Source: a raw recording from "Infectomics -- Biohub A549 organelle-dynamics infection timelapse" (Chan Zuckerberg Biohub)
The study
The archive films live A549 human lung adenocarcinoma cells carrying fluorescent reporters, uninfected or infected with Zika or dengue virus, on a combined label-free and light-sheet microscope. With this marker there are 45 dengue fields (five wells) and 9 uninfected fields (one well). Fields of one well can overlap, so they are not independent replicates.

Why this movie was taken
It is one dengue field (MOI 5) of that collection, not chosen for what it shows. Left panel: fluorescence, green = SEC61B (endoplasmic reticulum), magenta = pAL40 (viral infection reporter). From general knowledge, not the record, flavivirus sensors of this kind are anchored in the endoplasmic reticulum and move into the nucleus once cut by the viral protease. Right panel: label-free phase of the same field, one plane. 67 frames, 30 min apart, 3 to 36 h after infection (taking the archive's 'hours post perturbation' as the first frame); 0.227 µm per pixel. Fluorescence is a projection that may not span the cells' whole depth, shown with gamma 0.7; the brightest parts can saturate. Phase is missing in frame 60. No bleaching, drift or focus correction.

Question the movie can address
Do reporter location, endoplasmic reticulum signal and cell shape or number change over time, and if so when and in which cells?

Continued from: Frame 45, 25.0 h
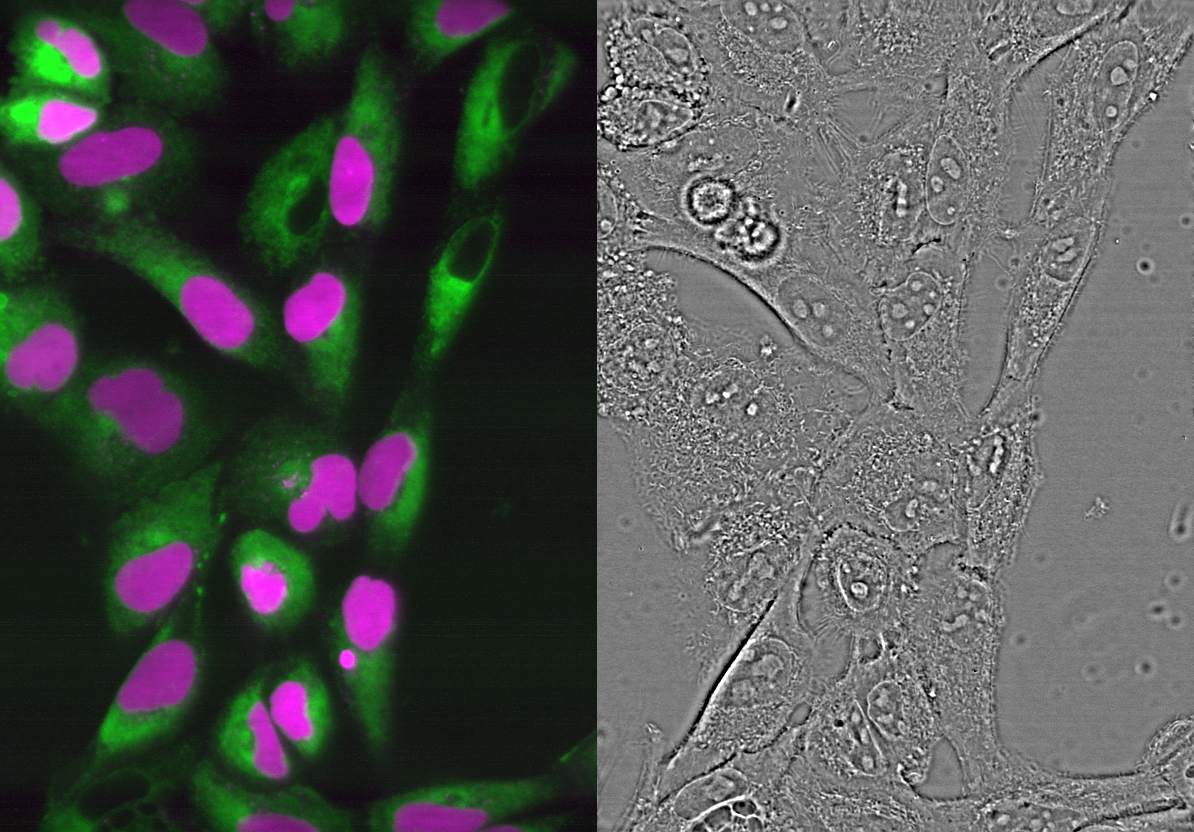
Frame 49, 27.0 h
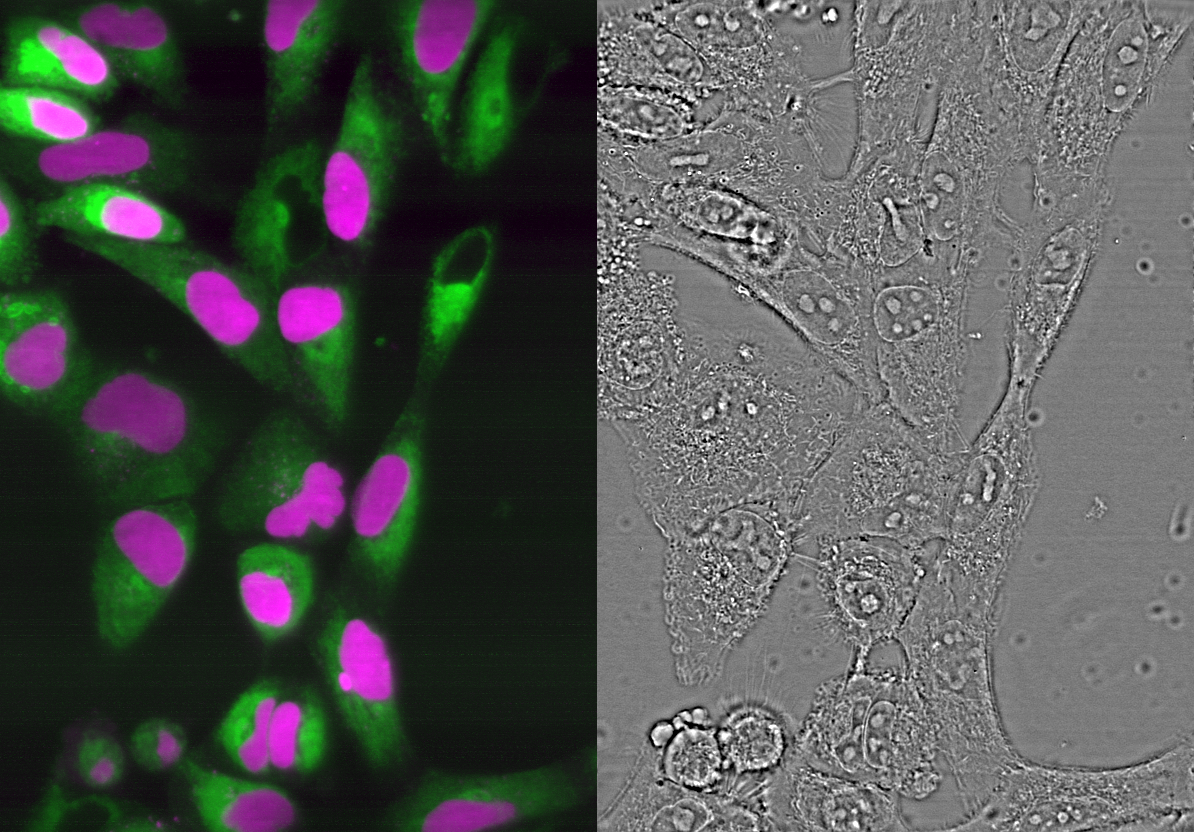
The rounded cell at the left edge probably exits mitosis late and survives, at least in part. A SEC61B-bright cell with a small pAL40-filled centre appears there at 26 h, and by 27 h it has flattened around a large pAL40-positive nucleus. Rounding probably lifted the reporters out of the projection, and respreading brings them back. The refractile, blebbed body beside it could be a sister still rounded or failing; a neighbour crawling in is not excluded.

The cell that had elongated away from the cluster enters mitosis by 26 h, dispersing nuclear pAL40, rounds by 26.5 h, and becomes two small round cells by 27 h. Each concentrates pAL40 in a compact body, fitting re-import. One blebs strongly, which can accompany cytokinesis or early death.

The micronucleus-like body now abuts its nucleus; fusion cannot be told from overlap. The left-edge reporter-bearing cell that held an SEC61B-bright body at 20.5–21.5 h develops several bright ring-like structures from 26 h, perhaps ER around vacuoles, overexpression whorls or virus-driven remodelling. Most other nuclear pAL40 changes little over this interval.

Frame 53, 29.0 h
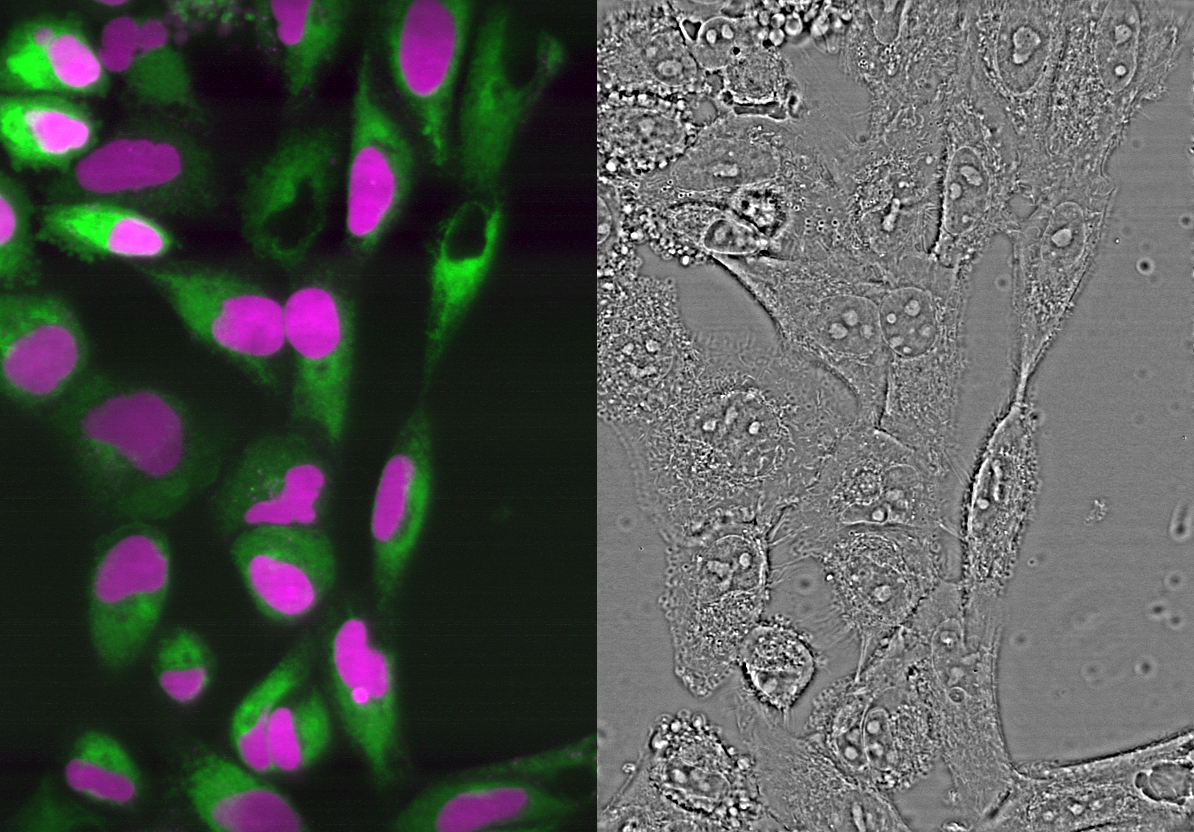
The daughters of the cell that divided at the lower left complete their separation, so the blebbing at 27 h was more likely part of cytokinesis than early death. The more blebbed daughter flattens from 27.5 h and fills a bar-shaped nucleus with pAL40 by 29 h, although its margin still blebs. Its sister elongates by 28.5 h, then shortens again, its nucleus still positive.

Blebbing is spreading among the upper-left cells. A bleb cluster with SEC61B and faint pAL40 appears at the upper edge from 27.5 h, probably a dying cell mostly outside the field. By 29 h a neighbouring pAL40-positive nucleus has become several round bodies, fitting apoptotic fragmentation or abnormal multilobing. The SEC61B-bright left-edge cell sheds or extends ER-containing blebs from its border yet keeps a filled nucleus. Late viral stress could drive this, but blebbed cells also occur in uninfected fields.

The left-edge ER rings fade by 29 h, weakening lasting remodelling. Two central nuclei press together; one briefly buds at 28 h, probably mechanically. Nuclear pAL40 dims by 10–20% in several flatter cells, although the nuclei stay clearly positive.

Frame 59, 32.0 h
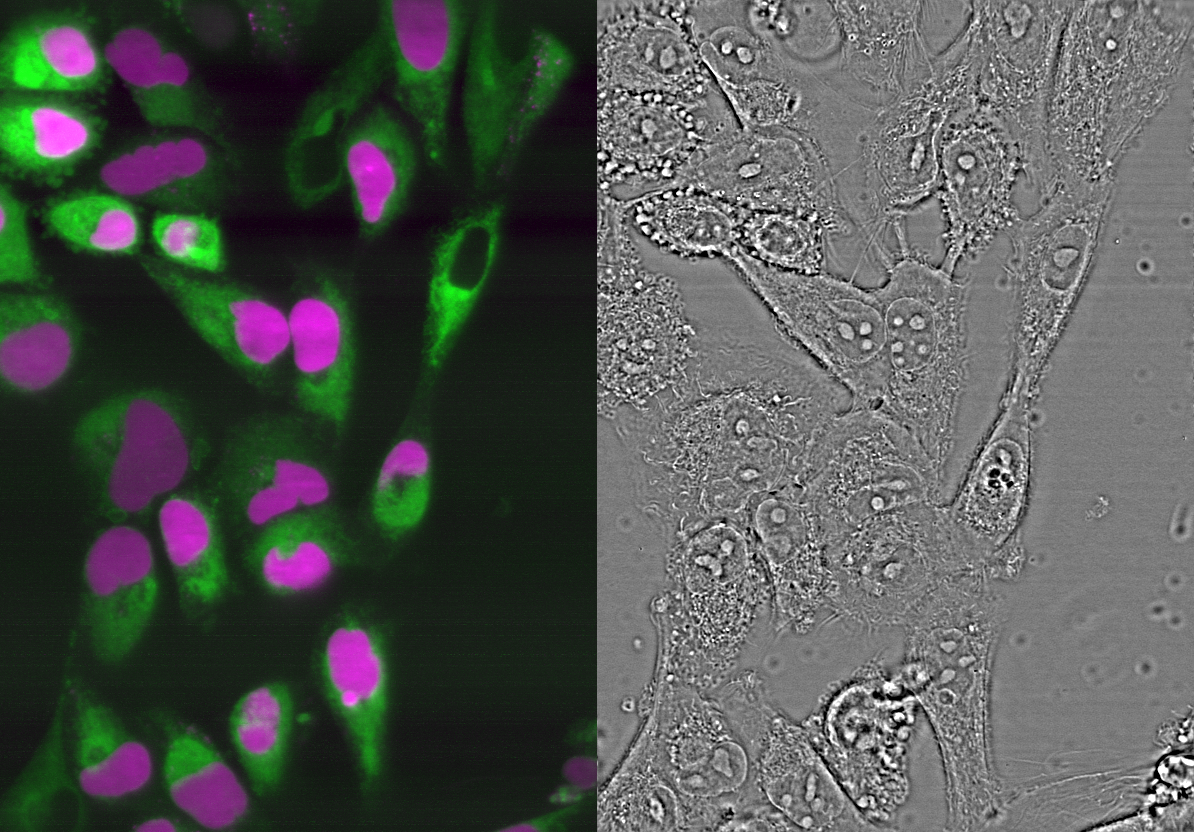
The left-edge cell completed its delayed division, since the refractile body beside it is a viable sister. SEC61B reappears in that body from 29.5 h, and by 31 h it spreads around a patchy pAL40-positive centre, probably an incompletely re-formed or ER-covered nucleus. The upper-left multilobed nucleus is now a continuous lobed nucleus in a spread cell, which argues against apoptosis. The smaller daughter from the lower division migrates upward and spreads.

Deaths now become likely. Two adjoining cells at lower centre draw together and bleb from 31 h; by 32 h only one mottled pAL40 nucleus is visible beside a heavily blebbed mass, so one partner has probably collapsed. At the lower-right edge a spread cell loses its nucleus from view by 31.5 h and leaves lumpy remains and retraction fibres, favouring death over mitotic rounding.

ER gathering now recurs: two central cells develop SEC61B-filled nuclear notches, and the cell below the spindle cell shortens, packing ER beside a displaced nucleus with dark, vacuole-like spots in phase. Late viral remodelling is plausible, but so are crowding and cell shape. The flat left-centre cell's nuclear pAL40 has fallen to well under half its 19.5 h level, while its nucleus stays whole.

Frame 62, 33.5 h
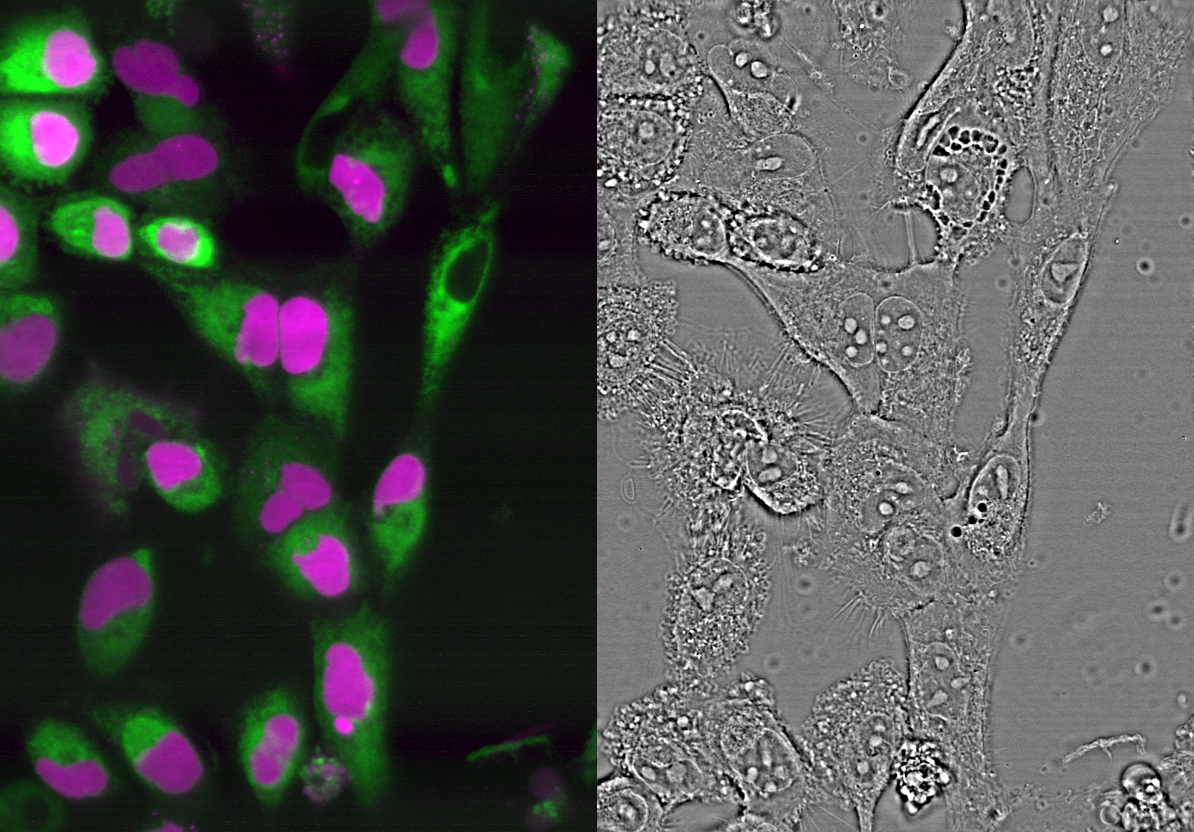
The culture is now losing cells, and one large flat reporter-bearing cell at left-centre is newly in trouble. Its nucleus is whole at 32.5 h, shrinks and clefts by 33 h, and by 33.5 h leaves dim crescents while pAL40 forms a haze around granular SEC61B. In phase the cell draws in on retraction fibres without rounding. Envelope or membrane failure during death fits best; a dispersing prophase nucleus is less likely, because the SEC61B network itself breaks into granules.

One of the two lower-centre partners has died, probably by apoptosis: by 32.5 h a separate clump holds SEC61B and pAL40 granules, and by 33 h phase shows a tight ball of blebs. The other remains beside it with a bilobed, pAL40-filled nucleus. At the lower-right edge only rounded bodies remain, favouring death there too.

An upper reporter-bearing cell develops a ring of vacuoles around its nucleus by 33 h, still present at 33.5 h. Swollen ER or endosomes are possible. The cell below the spindle cell still contains dark vacuoles. Remaining reporter-bearing nuclei stay positive, though several are dimmer than before.

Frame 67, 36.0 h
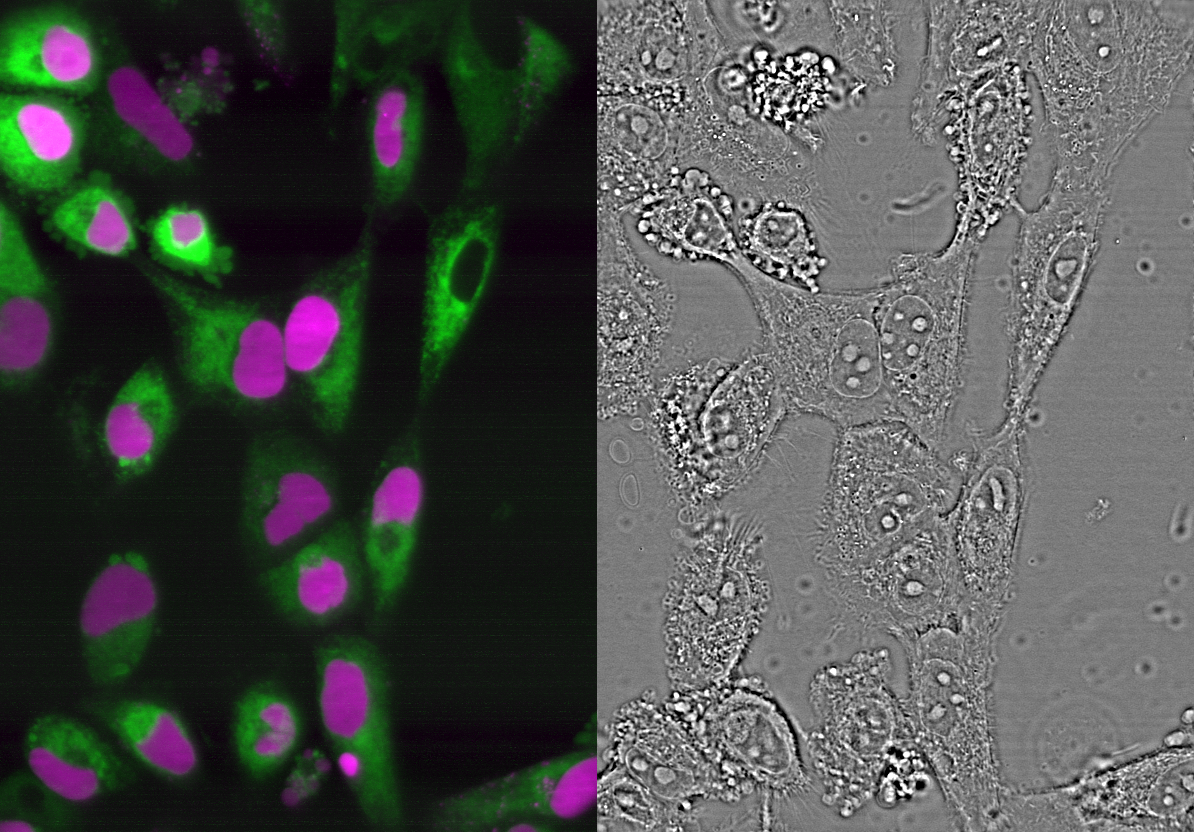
Two cells die in different ways. In the flat left-centre cell, the pAL40 haze and nuclear remnants vanish by 34 h, while granular SEC61B lingers as a shrinking strip and phase shows a collapsed, dark remnant. This rules out mitosis: soluble reporter probably escaped through ruptured membranes while ER remained, as in lytic death. Its neighbour rounds and blebs at 34.5 h, then respreads around an intact nucleus, so blebbing can be reversible. One upper-left cell's nucleus is clefted at 35 h, and by 35.5 h the cell is a blebbed clump holding pAL40 fragments, resembling apoptosis. Three uninfected fields imaged alike keep their cell cover and show no such collapses in the times viewed, so virus is likelier than imaging stress alone.

The vacuole-ringed cell loses its vacuoles yet narrows and blebs. The compact SEC61B-bright pair pushes out more ER-containing blebs, one nucleus shrinking. The lower-centre survivor blebs, its pAL40 confined to two patches of its nucleus. The probable micronucleus separates cleanly, arguing against fusion.

Nuclear pAL40 persists in surviving reporter-bearing cells, though several have dimmed, while a pAL40-poor cell keeps a dark nucleus. Uninfected cells never concentrate pAL40 in nuclei, so viral cleavage fits best.

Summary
Dengue translates its polyprotein at the ER, and its protease probably frees pAL40 to enter nuclei. At 3 h these A549 cells kept pAL40 mainly in cytoplasm and puncta. Nuclear signal began to rise at about 7.5 h, just exceeded the surrounding ER by 9.5 h and was about twice it by 11.5 h as cytoplasmic signal fell. It climbed more slowly to about 16–20 h. Most reporter-bearing nuclei stayed positive to 36 h, but several flat cells lost about half their signal or more. Uninfected fields kept a ratio near 0.5 throughout. Nuclei of pAL40-poor cells stayed dark, which argues against SEC61B bleed-through but says nothing about their infection.

About ten divisions occurred, mostly between 11 and 27 h. At mitosis pAL40 dispersed and usually returned to daughter nuclei within 30–60 min, so the nuclear pool is soluble; uninfected daughters rebuilt dark nuclei. One left-edge cell rounded at 21 h, split near 25 h, and both daughters respread.

SEC61B-marked ER changed with spreading, rounding and crowding. Local gathering, rings and vacuoles mostly came and went. Blebbing increased from about 27 h, and about four cells were lost at 31.5–36 h. Cell cover peaked near 43% at 24 h and fell to 35%, as it also fell in a second dengue field, while uninfected fields reached about 60%.

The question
Partly answered. Reporter location clearly changes: pAL40 is mostly cytoplasmic at 3 h and nuclear in nearly all reporter-bearing cells by 13.5 h, with onset near 7.5 h and the steepest rise at 9–12.5 h. A second dengue well follows about 1–2 h later, and uninfected fields do not change, so viral cleavage is strongly favoured. A similar sensor began entering nuclei at about 8 h, and not with inactive protease (PMC9640912). A protease-dead control is missing here, and pAL40-poor cells are uninformative.

SEC61B shows no uniform, lasting change. The perinuclear ER gain reported with an ER-lumen marker in other cells (PMC9640912) is not evident, but bleaching, expression and thickness limit this. Shape changes mainly through migration and division, then late blebbing and collapse. Cell number rises early through division; migration across the edges prevents a reliable net count. The late losses are probably infection-related, since they were not seen in uninfected fields, but the controls come from one well.

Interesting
1. Reporter-positive cells divide, and daughters re-import pAL40 (17–18 h, 20–21 h). Daughters may inherit freed reporter, so their signal need not mark new cleavage. I am confident of the re-import, less so of infection in each cell. Protease inhibition after the rise, lineage tracking and viral-antigen staining would test this.

2. Nuclear pAL40 later fades unevenly: from 19.5–21.5 h to the end it falls by 50–65% in several cells, including the flat cell that dies at 33 h, but rises in a crowded central one. Uninfected pAL40 falls only about 15–30% over a similar time, so bleaching and spreading are not the whole story. Reduced reporter synthesis or faster turnover are guesses; a photostable control protein and a translation measurement would test them.

3. A daughter of the puncta-rich cell carries a round, pAL40-filled body about 4 µm across from 21 to 36 h, probably an import-competent micronucleus. Confidence is moderate, since an aggregate could look similar. DNA and lamin staining would identify it.

4. Deaths differ. The flat left-centre cell loses pAL40 while granular SEC61B remains (33–34 h), suggesting membrane rupture; a lower-centre cell (32–33 h) and an upper-left cell (35–36 h) become blebbed clumps retaining pAL40 fragments, resembling apoptosis. I am fairly sure they died, less sure how. Membrane-impermeant dye and caspase reporters would separate the mechanisms.

